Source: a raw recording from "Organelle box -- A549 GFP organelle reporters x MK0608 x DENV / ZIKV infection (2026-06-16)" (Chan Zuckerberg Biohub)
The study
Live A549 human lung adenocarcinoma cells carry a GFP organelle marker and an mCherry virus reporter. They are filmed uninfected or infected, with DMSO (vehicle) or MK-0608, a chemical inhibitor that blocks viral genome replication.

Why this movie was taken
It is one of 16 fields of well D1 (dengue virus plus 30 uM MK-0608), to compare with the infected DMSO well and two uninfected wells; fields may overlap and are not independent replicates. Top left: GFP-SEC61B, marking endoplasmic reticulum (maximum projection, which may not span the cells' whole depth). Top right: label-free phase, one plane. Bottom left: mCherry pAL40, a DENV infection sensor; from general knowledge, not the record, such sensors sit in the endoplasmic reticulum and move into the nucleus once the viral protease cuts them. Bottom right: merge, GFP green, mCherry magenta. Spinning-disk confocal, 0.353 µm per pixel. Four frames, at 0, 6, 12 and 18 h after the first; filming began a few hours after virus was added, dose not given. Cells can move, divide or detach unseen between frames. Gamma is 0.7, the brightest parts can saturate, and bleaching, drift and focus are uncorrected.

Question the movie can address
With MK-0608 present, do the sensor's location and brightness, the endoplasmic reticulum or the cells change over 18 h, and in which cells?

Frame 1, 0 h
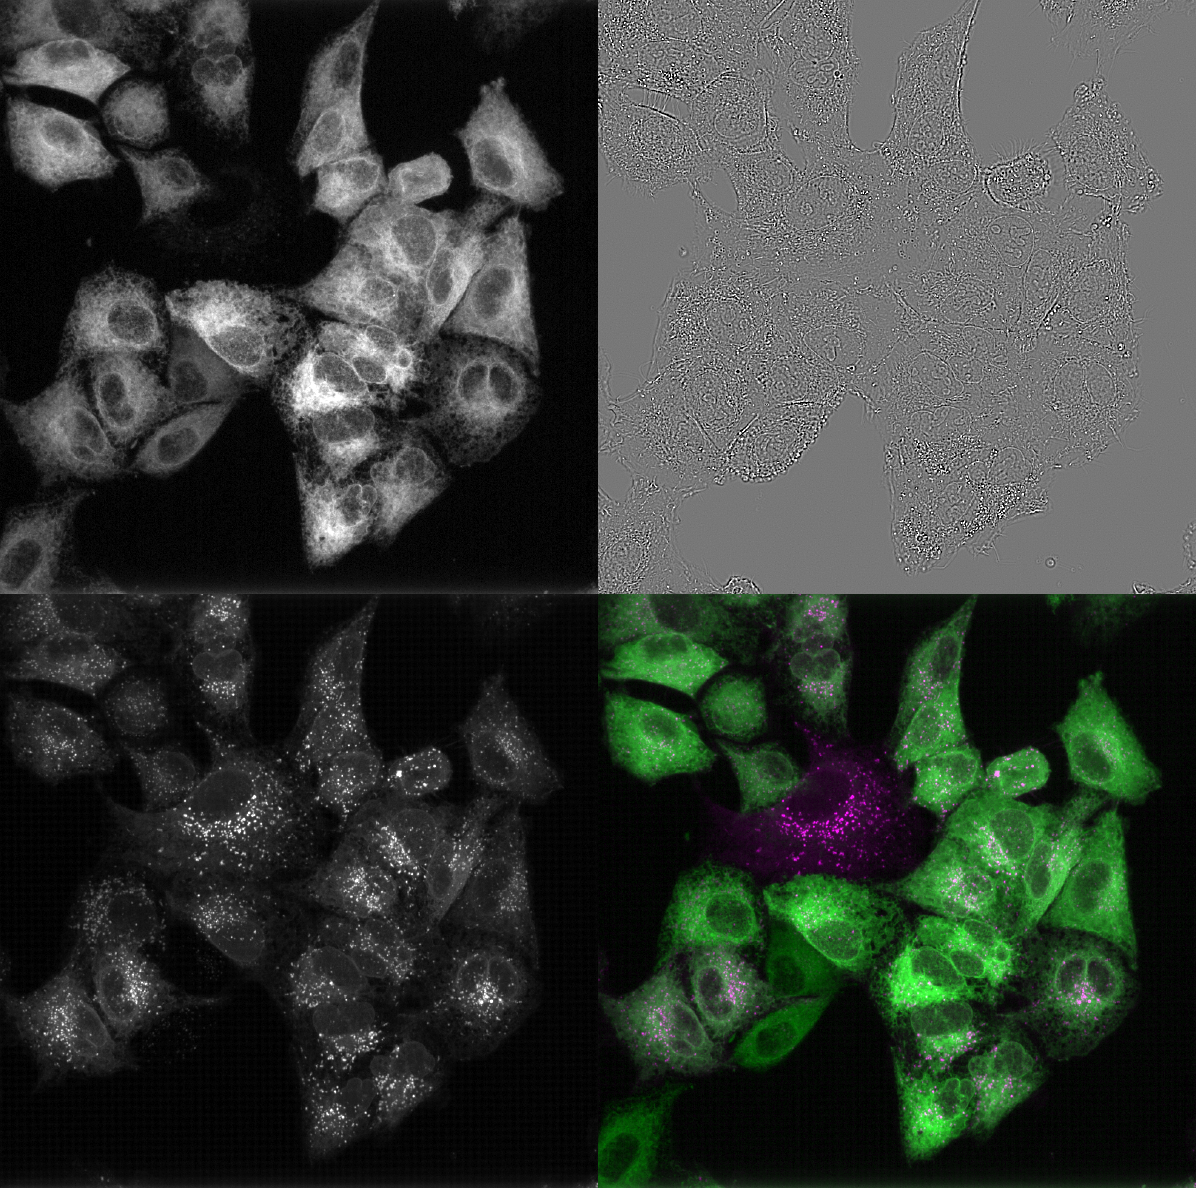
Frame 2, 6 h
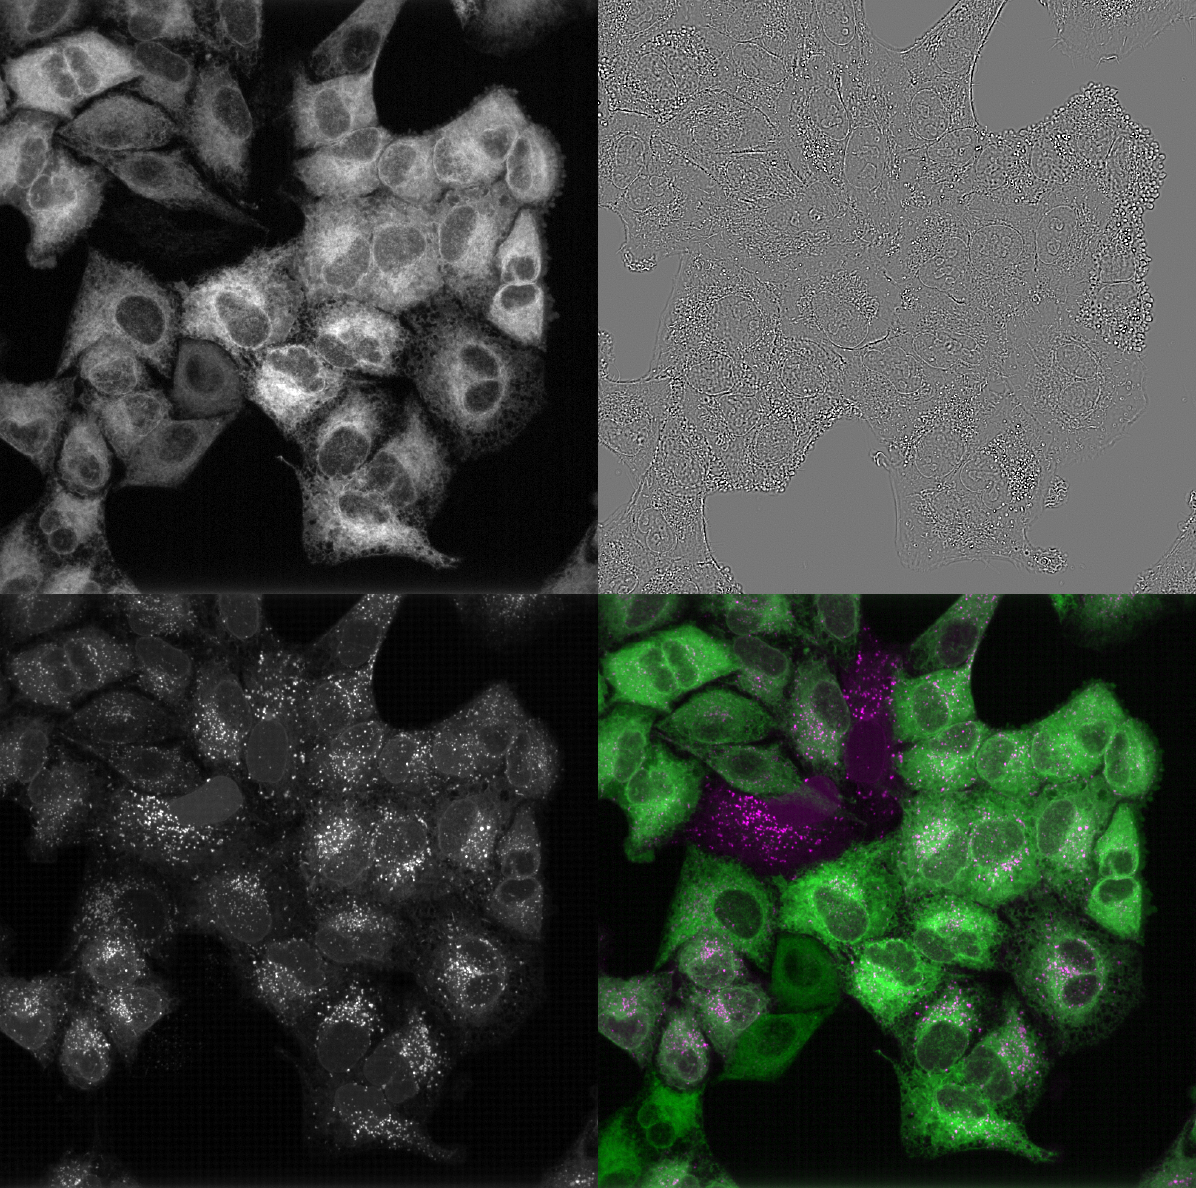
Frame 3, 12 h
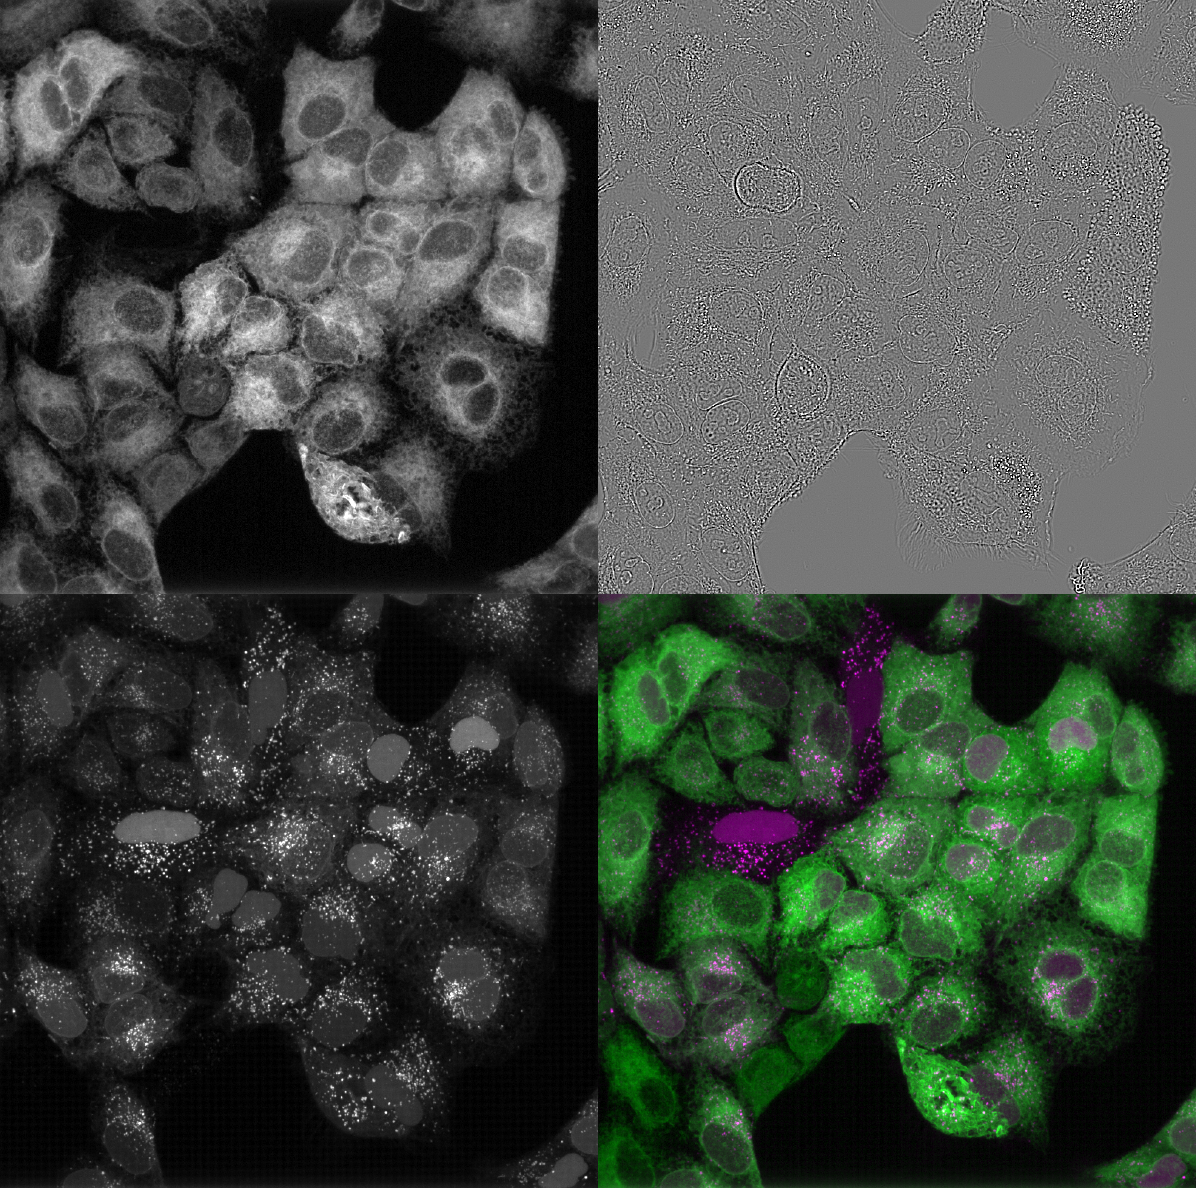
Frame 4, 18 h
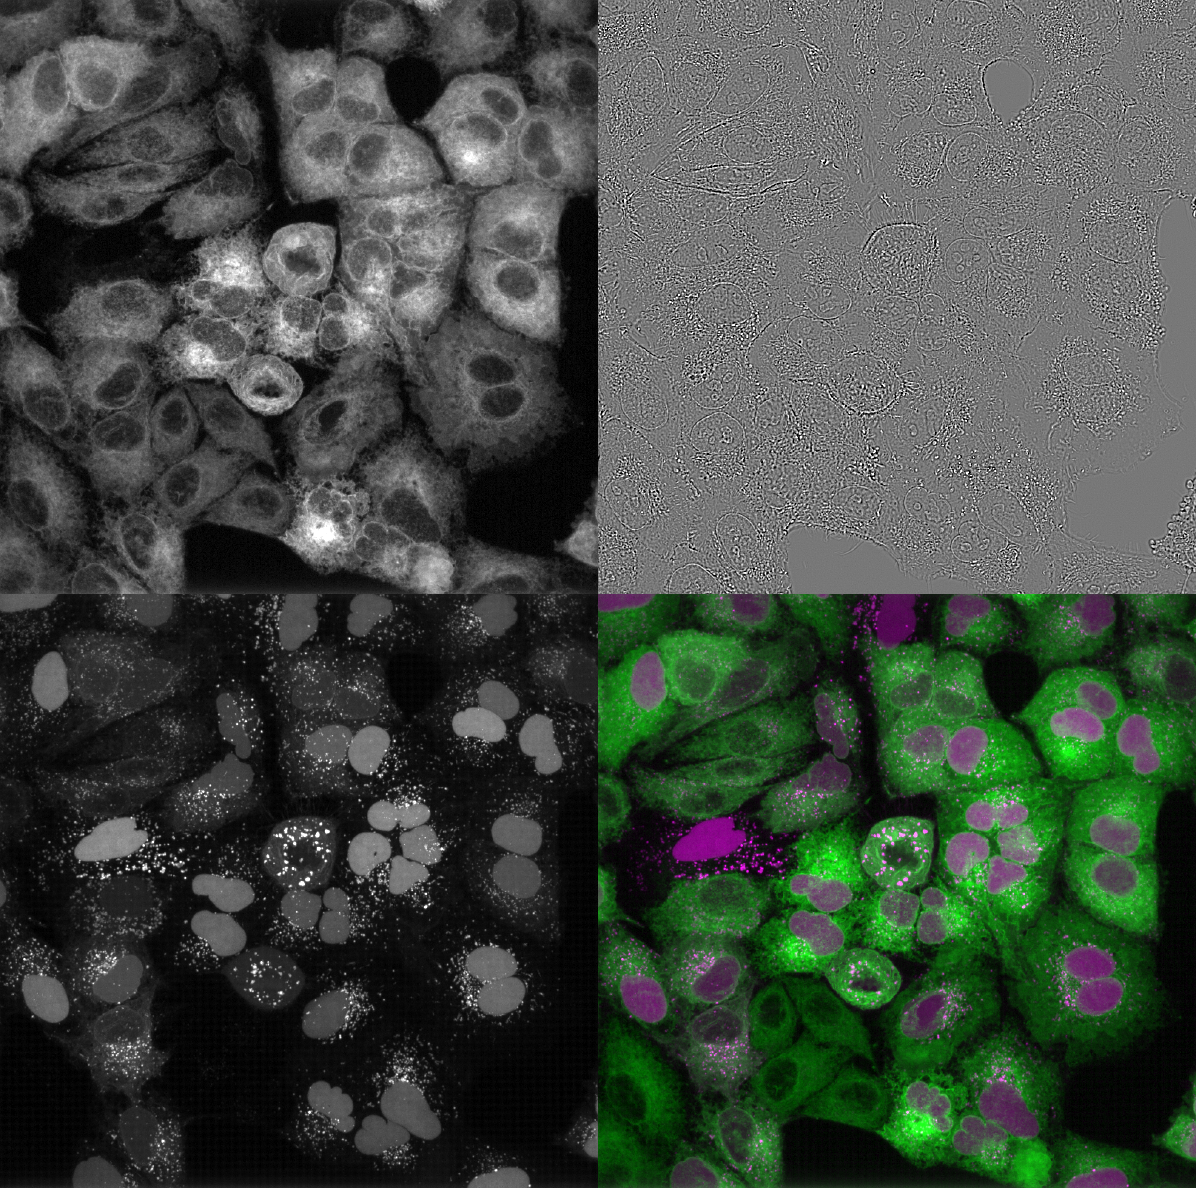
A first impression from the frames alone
Sensor is cut in most sensor-expressing cells despite 30 uM MK-0608, but later than without drug. No nucleus is strongly filled with mCherry at 0 h, one clearly is at 6 h, many are at 12 h and most sensor-bearing cells at 18 h. The earlier notes record no such filling in uninfected fields, and earlier filling in an infected field without drug. A polymerase inhibitor should keep protease scarce, so the late rise implies one of three things: replication escaping or outlasting the drug, drug loss or slow conversion to triphosphate in A549 cells, or slow accumulation of cleaved sensor from a little protease made from incoming genomes. The last needs no escape at all: a stable, nuclear-retained mCherry integrates weak protease activity over time, so a delayed readout could overstate replication.

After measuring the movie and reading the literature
Dengue sensor fires about six hours late under drug
In lung cells exposed to dengue virus and a drug that blocks viral genome copying, a fluorescent infection sensor still filled 35 of 47 nuclei in one field and 33 of 58 in another by 18 hours, later and less completely than in the drug-free well, while about 3% of nuclei filled in the uninfected fields.

What could not be tested comes first: no RNA, titre, replicate well, drug-addition time or polymerase-dead control is available, so the cause of the delay is untested.

The observation holds. In the main drug-treated, DENV-exposed field no nucleus is strongly filled with mCherry at 0 h, one GFP-negative cell clearly is at 6 h, and many are later. A detector of smooth, bright nuclei (N/C>4) counts 0, 1, 8, 19 across the frames; a second drug field 1, 0, 7, 26; two infected DMSO fields 0, 5, 25, 41 and 0, 5, 39, 47; uninfected fields never exceed 1. The order survives other cutoffs and scaling to each field's 0 h brightness. By hand at 18 h, about 35 of 47 and 33 of 58 nuclei are filled with drug, 57 of 60 in one DMSO field, and about 1 of 38 and 1 of 30 uninfected. "Most" is fair for the main field and marginal for its sister. The hand measure falsely scored 5 of 14 in a sparse uninfected 0 h field, so early ratios carry no weight.

Filling follows infection, not the drug alone, and trails the DMSO well by about one 6 h frame. It is also less complete: filled nuclei at 18 h reach N/C 10.7 and 7.1 with drug against 16.8 and 13.4 without, and keep more cytoplasmic signal. In the second drug field the field-wide mCherry median even rises. That pAL40 filling reads protease cleavage is inferred from related sensors.

Slowed but continuing replication is my preferred reading, at about 55%. Onset is staggered, and 6 of 9 tracked cells rise most in the last interval. Against it, 2 of 3 filling cells visible at 0 h were already rising by 6 h, so there is no general silent lag. Published potency makes partial inhibition plausible: EC50 5-15 uM for other flaviviruses and a 1.7 log10 drop in ZIKV RNA at 22 uM, although 11 uM almost abolished antigen. MK-0608 is active in A549.

The idea that a stable sensor integrates protease from incoming genomes stays open at about 22%; weaker conversion fits it. Late addition, drug loss and well differences also remain. Drug fields began with more sensor signal, though scaling did not remove the lag.

Projection, gamma and saturation could shift baselines but not create the infected-uninfected difference.

No paper accompanies the record. The nearest, FlavER, shows translocation without drug in the passages read. What is left is a live single-cell delay under MK-0608, in one well: a new case of a known kind.

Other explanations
1. Sensor integrates protease translated from incoming genomes, no replication needed: about 22%.
- For: cleaved mCherry stays in the nucleus; conversion is less complete under drug (N/C 7-11 vs 13-17); some cells rise from 0 h.
- Against: it must fill most nuclei in 18 h; staggered late onset is less natural. Steadily accumulating protease gives accelerating product, so late rises do not exclude it.

2. Drug added late, lost or slowly activated: about 12% as a separate cause; overlaps with the best explanation. Addition time is not in the record. No test here.

3. Well-to-well difference in dose, density or sensor level: about 10%.
- For: one well per arm; D fields start with more sensor signal (0.049-0.056 vs 0.030-0.043).
- Against: the lag survives scaling to each field's 0 h level.

4. Artefact: about 1%. Maximum projection is stated for GFP; the mCherry projection is not stated. Out-of-focus or projected cytoplasm, gamma and saturation could raise baseline N/C and blur small differences, but contrast is fixed and uninfected fields processed the same way stay at 0-1 counts. Four frames at 6 h spacing limit the delay to about one frame; excerpting cannot create the infected/uninfected difference.

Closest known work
Nearest opened: PMC9640912, FlavER ER-anchored NLS reporter in DENV-infected U2OS cells. Same: live nuclear translocation on infection, absent in mock; starts about 8 h post infection, half-maximum about 14 h. Differs: no polymerase inhibitor in the passages read; use in antiviral screens is proposed only. Left as new: a live single-cell delay, and less complete conversion, under MK-0608 in A549, in one well.

PMC12336820 (opened), same sensor family. Same: live cleavage kinetics, translocation from about 12 h post infection, motif-dependent delay. Differs: no MK-0608 in the passages read.

PMC12928577 (opened), MK-0608 active against DENV2 in A549, 4G2 antigen at 24 h, MOI 2, 2 h pretreatment in the screen. Same: virus, cell line, drug. Differs: fixed endpoint, no protease sensor; the MK-0608 dose curve is in a supplement I could not see.

PMC4862633 (opened), 7DMA (= MK-0608) on ZIKV in Vero. Same: drug; partial inhibition near this dose (1.7 log10 at 22 uM). At 11 uM antigen was almost completely blocked, which contrasts with this movie. Differs: virus, cell, readout.

PMC5697845 (title and abstract only), DENV NS3-protease biosensor with nuclear Cre.

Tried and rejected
Median-filter thresholds counted puncta and uncut cells as filled; only the field medians are used. GFP-dark nucleus segmentation outlined cytoplasmic gaps and returned no numbers. N/C>2 was too loose (29% and 37% of uninfected nuclei at 18 h), so >4 was used. N/C in sparse 0 h fields rejected (false 5 of 14 in A1). My first reading that switched cells convert as fully as untreated ones, after a 6 h flat lag, was withdrawn: scaled levels show less complete conversion, and only 1 of 3 cells was flat. D5, D8, B2 and A6 were not opened (limit of 5). GFP changes were viewed but not measured.

